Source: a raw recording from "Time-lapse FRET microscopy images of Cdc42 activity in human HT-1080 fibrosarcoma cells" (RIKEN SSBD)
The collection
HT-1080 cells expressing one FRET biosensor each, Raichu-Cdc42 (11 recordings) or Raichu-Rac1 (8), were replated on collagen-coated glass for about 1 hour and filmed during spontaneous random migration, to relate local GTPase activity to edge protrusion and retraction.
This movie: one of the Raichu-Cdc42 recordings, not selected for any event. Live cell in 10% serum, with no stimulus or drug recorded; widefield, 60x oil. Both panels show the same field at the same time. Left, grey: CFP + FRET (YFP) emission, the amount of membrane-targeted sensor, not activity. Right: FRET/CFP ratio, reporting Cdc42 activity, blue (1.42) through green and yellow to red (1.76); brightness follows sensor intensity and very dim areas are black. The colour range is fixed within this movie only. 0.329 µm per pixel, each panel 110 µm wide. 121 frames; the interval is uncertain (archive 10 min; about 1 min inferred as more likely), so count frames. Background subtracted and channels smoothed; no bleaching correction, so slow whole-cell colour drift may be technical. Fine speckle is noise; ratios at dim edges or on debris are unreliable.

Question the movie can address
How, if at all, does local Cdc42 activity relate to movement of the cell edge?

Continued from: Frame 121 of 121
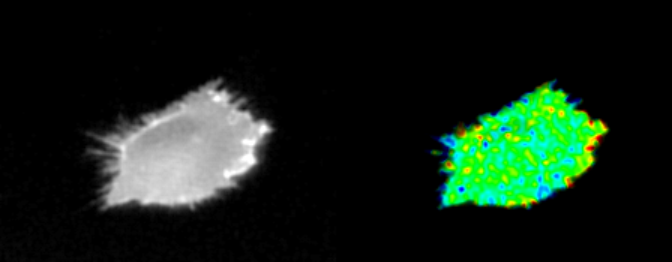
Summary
This migrating HT-1080 cell repeatedly builds and dismantles a front. Actin assembly probably extends lobes while actomyosin contraction draws other edges in, leaving fibres on the collagen; neither process is imaged. Raichu-Cdc42 reports the local balance of GEF and GAP activity.

Until about frame 23 the cell protruded in several directions, including a broad lobe with low Cdc42. By frames 27-47 that lobe led and the opposite end withdrew, with only intermittent Cdc42 patches at the front. Between frames 47 and 64 polarity reversed: the old front's Cdc42 fell at frame 49, just before it withdrew, and the former rear corner advanced with a persistent high-Cdc42 zone. This front stalled by frame 75 as its activity faded, then resumed in frames 79-90 as the other end narrowed into a low-Cdc42 tail. In frames 95-110 growth moved to the underside and then split between two protrusions. By frame 120 the axis had reversed again, and an active rim persisted at frame 121. The cell thus shuttled, ending less than one cell length from its start. The frame interval is uncertain, so real speeds are too.

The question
The movie answers this in part: local Cdc42 activity rises with edge speed, moderately but consistently. Compared with the cell average at each frame, the margin is high along about 73% of the clearly advancing edge and only 18% of the clearly retreating edge. Rim activity and edge velocity correlate at about 0.5, in every part of the movie though less at frames 23-29 and 110-120. The relation weakens but persists 3-9 µm inside the edge and after allowing for sensor brightness, so it is not only a thin-edge or moving-fold error. Two other Raichu-Cdc42 cells of the collection behave alike.

Timing favours activity that accompanies or follows movement: the match is best at the same frame or with activity one frame later. An earlier HT-1080 study also found edge change leading Cdc42 activity, by 6-8 min (PMC2573959). Local exceptions run both ways. Rims brightened before most growth at frame 82, and activity fell before withdrawal at frames 49 and 95. Cdc42 also explains only about a third of the variation: the first lobe grew at low activity (frames 1-23), the bump spread as its activity fell (86-90), and high activity outlasted protrusion (24-29) or flared during withdrawal (70-71). Unperturbed correlations cannot establish cause.

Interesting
1. The cell reverses along nearly the same axis and refills membrane between its own fibres (frames 46-47, 79-84, 110-120). Retained adhesions may guide renewed protrusion. The refilling is clear; guidance is a guess. Image paxillin and F-actin, sever fibres by laser, and compare regrowth there with fresh collagen.

2. A high-Cdc42 front meets a low-Cdc42 tail across a few micrometres at frame 86, then the boundary blurs into a gradient by frame 90 while the tail stays low. Local GAPs or restricted membrane exchange could separate the zones. I am moderately sure of the contrast and unsure of the cause. Image a GTPase-dead sensor as a control, measure membrane diffusion by FRAP, and deplete candidate GAPs.

3. Cdc42 activity tends to coincide with or trail edge advance, and often accompanies sensor-rich ruffles without net advance (frames 24-29, 110, 121). It may reinforce an established protrusion, ruffling or adhesion turnover more than start extension. In PDGF-stimulated fibroblasts Cdc42 even stays active through retraction (PMC4766498), unlike most withdrawals here. I am moderately confident of the timing and unsure of the role. Faster simultaneous-channel TIRF with actin and adhesion markers, plus local optogenetic Cdc42 activation, would test it.

